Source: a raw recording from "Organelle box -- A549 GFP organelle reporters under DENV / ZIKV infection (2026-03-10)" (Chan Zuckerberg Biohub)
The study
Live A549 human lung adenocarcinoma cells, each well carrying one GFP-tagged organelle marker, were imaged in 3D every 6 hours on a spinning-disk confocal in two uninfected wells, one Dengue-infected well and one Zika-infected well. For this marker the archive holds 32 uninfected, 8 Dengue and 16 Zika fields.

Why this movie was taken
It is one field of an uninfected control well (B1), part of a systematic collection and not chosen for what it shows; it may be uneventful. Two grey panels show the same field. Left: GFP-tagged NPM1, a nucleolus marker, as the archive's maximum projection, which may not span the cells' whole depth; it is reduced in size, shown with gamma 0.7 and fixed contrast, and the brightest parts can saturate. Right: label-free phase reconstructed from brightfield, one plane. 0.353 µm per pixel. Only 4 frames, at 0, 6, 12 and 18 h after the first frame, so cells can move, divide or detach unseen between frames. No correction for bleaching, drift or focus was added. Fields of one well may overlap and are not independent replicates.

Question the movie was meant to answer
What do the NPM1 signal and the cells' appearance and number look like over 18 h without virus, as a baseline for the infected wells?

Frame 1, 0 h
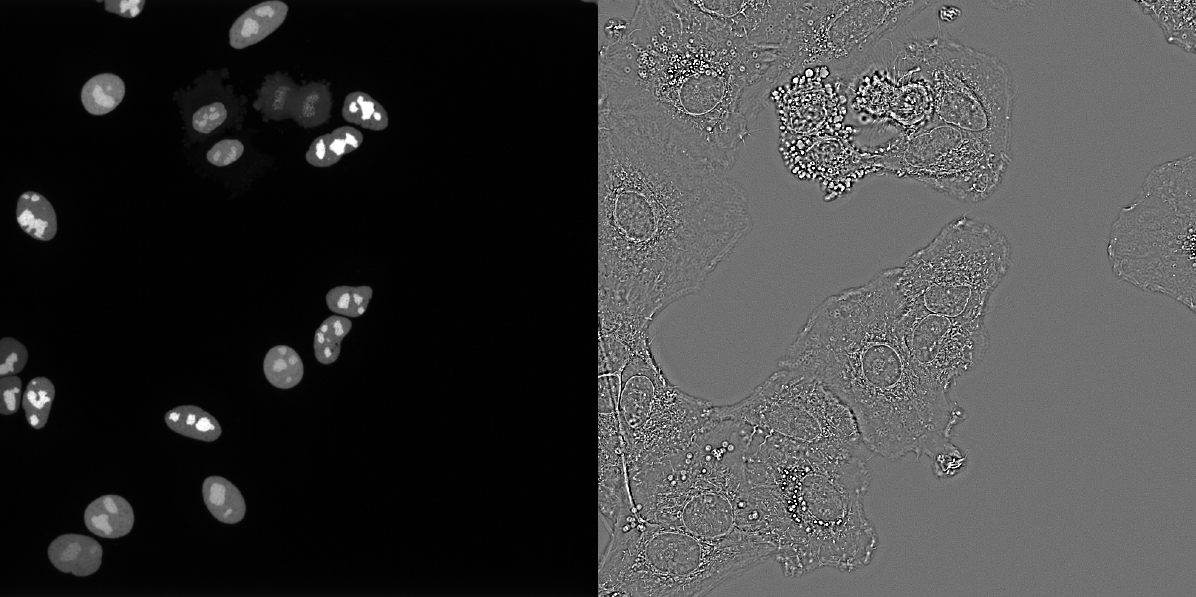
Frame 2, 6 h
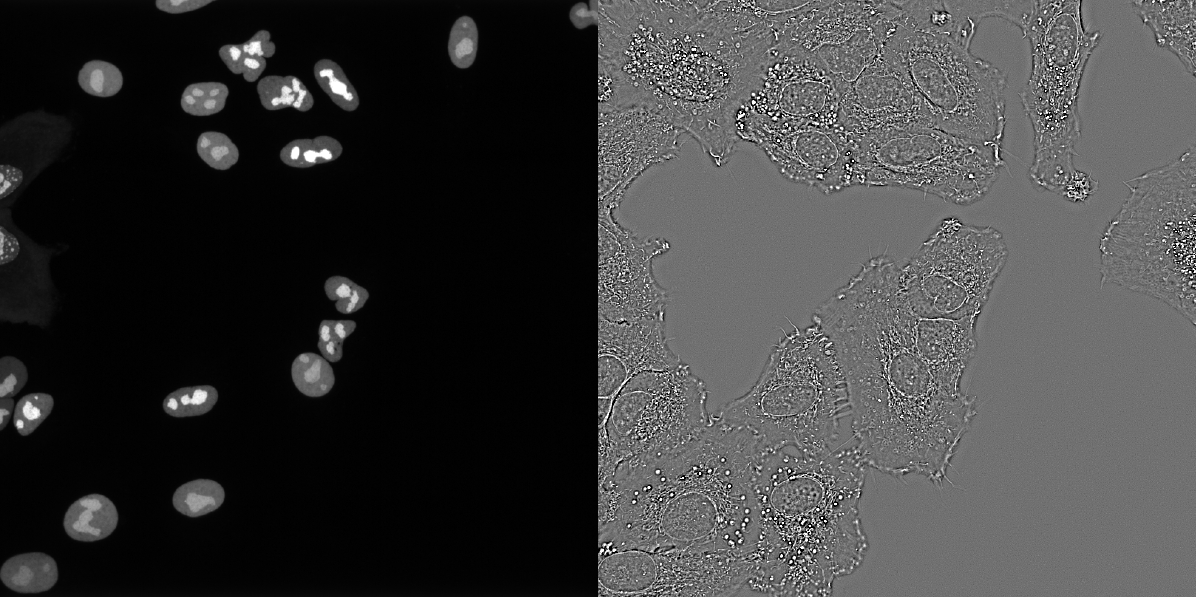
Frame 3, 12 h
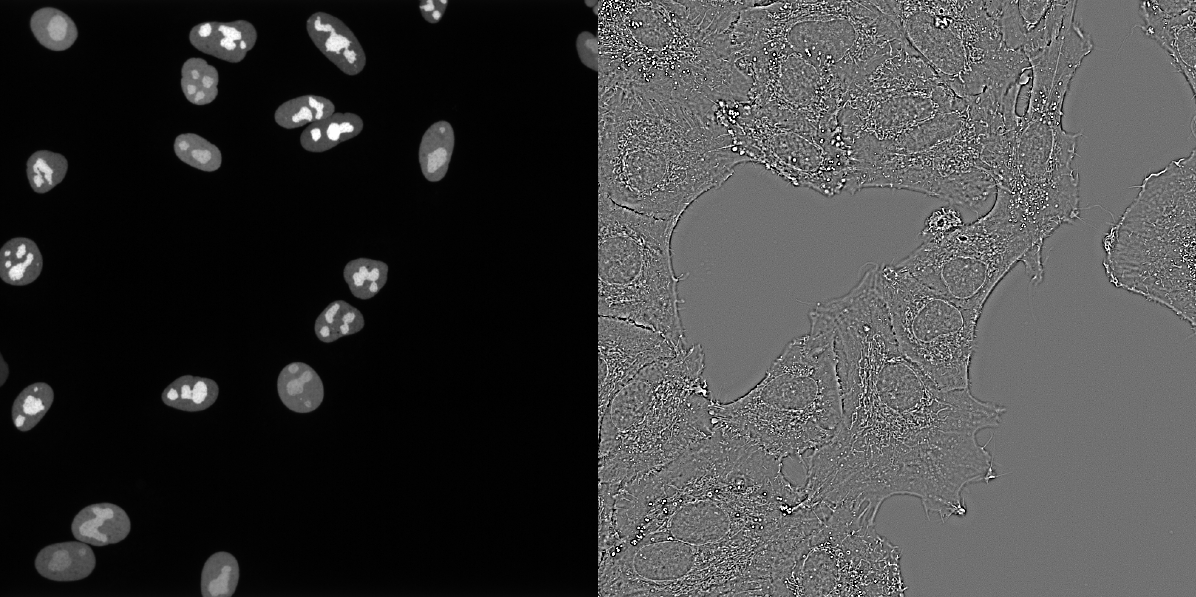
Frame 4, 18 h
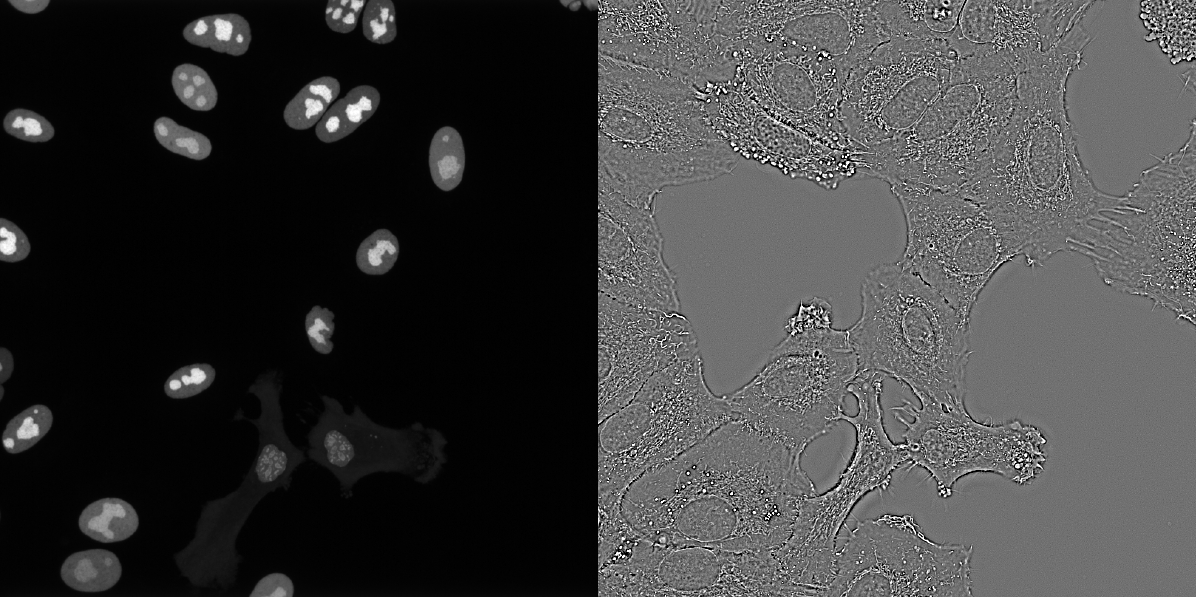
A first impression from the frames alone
Two stable NPM1 partitioning states, apparently shared by sisters. Nuclei fall into a weak nucleolar-contrast group, usually with brighter nucleoplasm, and a strong-contrast group. Followed nuclei keep their state, and probable sisters match: the 0 h daughters are both weak, the side pair both strong. A momentary stress response would not be expected to be so stable or to agree within lineages. Different tagged allele number, a subclone or an inherited ribosome-production state would fit. In a virus assay, this mixture could be mistaken for NPM1 release from the nucleolus.

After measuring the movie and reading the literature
Two lasting NPM1-GFP patterns in one cell line
Uninfected cells of this nucleolus-marker line fall into two groups, with the GFP-tagged protein concentrated about 4.5-fold or only about 2-fold in the nucleolus; 90 of 91 followed six-hour steps kept the group and 11 of 11 hand-picked daughter pairs matched, but the cause, perhaps a mixture of tagged versions, was not tested.

The cause of this pattern cannot be tested here: no genotype, subclone, total NPM1 stain, rRNA label or 3D stack is available. What can be tested, the pattern itself, holds.

NPM1 normally gathers in the nucleolus, with a smaller nucleoplasmic pool (established knowledge). In this uninfected A549 field some nuclei have bright nucleoli on a dark nucleoplasm, others pale nucleoli on a brighter one. After reversing the display gamma, 215 nucleus-frames from four uninfected fields form modes at ratios of 1.94 and 4.58, with 3 of 215 in the gap; 172 unsaturated ones give the same result. All five other movies opened show both modes.

The groups persist. Ninety of 91 automatic six-hour links in uninfected fields keep their class, or 119 of 122 with the two infected fields; I judged the three exceptions by eye to be linking errors. Eleven of 11 hand-picked sister pairs match, five weak and six strong, and agree in the ratio itself. The choice was not blind. One speckled, apparently prophase nucleus in B1 field 13 read 1.8 and was not linked, so rare switching is not excluded.

Weak cells have less GFP in nucleoli and more in nucleoplasm. Perinuclear GFP, nuclear area, nucleolus number and nucleolar phase contrast show no detected difference. Other measures do differ: weak cells have 13% lower mean GFP, a smaller GFP-defined nucleolar fraction (0.29 vs 0.36) and slightly more phase texture. The modes nonetheless remain at matched mean GFP (42 weak, 59 strong, 1 in the gap). Within weak cells the nucleolus follows nucleoplasm in proportion; within strong cells the ratio is graded.

The likeliest cause, at about 55% and by inference, is a mixed line in which some lineages carry an altered NPM1 fusion. Truncated EGFP-NPM1 lies in both compartments in HeLa, though it was only nucleoplasmic in HEK293, and tagged pools carry diverse alleles. An inherited nucleolar state, or competition with untagged NPM1, remains possible. Tagged-allele number alone fits poorly, because the two compartments change in opposite directions.

Could the processing create it? Saturation and gamma cannot. A projection missing nucleolar planes could dim nucleoli, but would not brighten nucleoplasm or track sisters; this is argued, not tested in 3D.

The practical point is counted: 14-45% of nucleus-frames in each uninfected field already resemble NPM1 leakage. Virus comparisons should class cells first or follow each from its start, and leave out prophase and early G1. What is new beyond the opened papers is this two-group behaviour in this line; my searches found no report of it, but two were refused.

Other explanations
1. Heritable nucleolar or ribosome-production state in genetically equal cells (about 0.18). For: persistence, sister match, smaller nucleolar fraction, slight phase-texture difference. Against: nearly empty gap; no detected difference in nucleolar phase contrast or number, though one-plane phase is insensitive.
2. Same fusion, different number of tagged alleles or amount of competing untagged NPM1 (about 0.15). For: inherited, discrete, 13% lower mean GFP. Against: the two compartments change in opposite directions; tagged dose alone should scale both. Competition was not tested.
3. Concentration effect (about 0.04). Against: modes persist at matched mean GFP. Two very bright DENV-field nuclei with R 1.5-1.8 may be extra expression, but their nucleoli saturate.
4. Momentary stress, phototoxicity or cell cycle (about 0.04). Against: 18 h persistence and passage through mitosis. Prophase and early G1 do mimic weak briefly.
5. Free GFP added (about 0.01). Against: perinuclear grey 3.52 vs 3.48; nucleolus lower, not higher.
6. Projection or display artefact (about 0.03). Saturation and gamma are rejected by the unsaturated, linearised fit. A projection missing the nucleolar planes could lower nucleolar signal, but would not raise nucleoplasm or stay with sisters. 3D was not available, so this is argued, not tested.

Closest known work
Nearest for the pattern: PMC3902904 (opened). Same: EGFP-tagged NPM1 variant B23.2, without its C-terminal 35 residues, lies in nucleoplasm and nucleolus, while full-length is mainly nucleolar. Differs: transient expression in HeLa, no mixture in one reporter line.
Nearest for a mixed line: PMC11037917 (opened). Same: clones from a tagged pool carry tag, mutated tag, indel and wild-type alleles. Differs: iPSCs, anillin and RhoA; homozygous vs heterozygous brightness rather than localisation.
PMC5707013 (opened): eGFP-NPM1 R2 is only nucleoplasmic in HEK293. This partly disagrees with the proposed fit, since weak cells here still mark nucleoli.
PMC11098740 (opened): tagged pools; NPM1 relocates with some compounds.
PMC11312075 (opened): review; AML mutations make NPM1 cytoplasmic, not seen here.
PMC5133708 and PMC5709411 (abstracts only): stress releases NPM1; Zika can disrupt nucleoli.
Left as new: the two-group ratio, its persistence and sister match in this A549 NPM1-GFP line.

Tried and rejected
- Saturation: unsaturated nuclei keep both modes.
- Three automatic switches (1 in A1 field 9, 2 in ZIKV field 3): judged by eye as neighbour swaps or a link to a newborn nucleus; not proved.
- Spatial patchiness: nearest neighbours agree in 150 of 215 vs 136 expected, a weak excess that includes sisters.
- Phase nucleolar contrast: positive in both classes, no difference (p=0.89). Phase texture of the whole nucleus: slight difference (p=0.018).
- Virus effect on the weak share: not judged; one field per virus, and uninfected fields already vary 14-45%. DENV frame 2 is globally dim and gave no scored nuclei.
- Not done: 3D ratios, blinded lineage choice, manual tracking of every nucleus. Two last searches were refused.

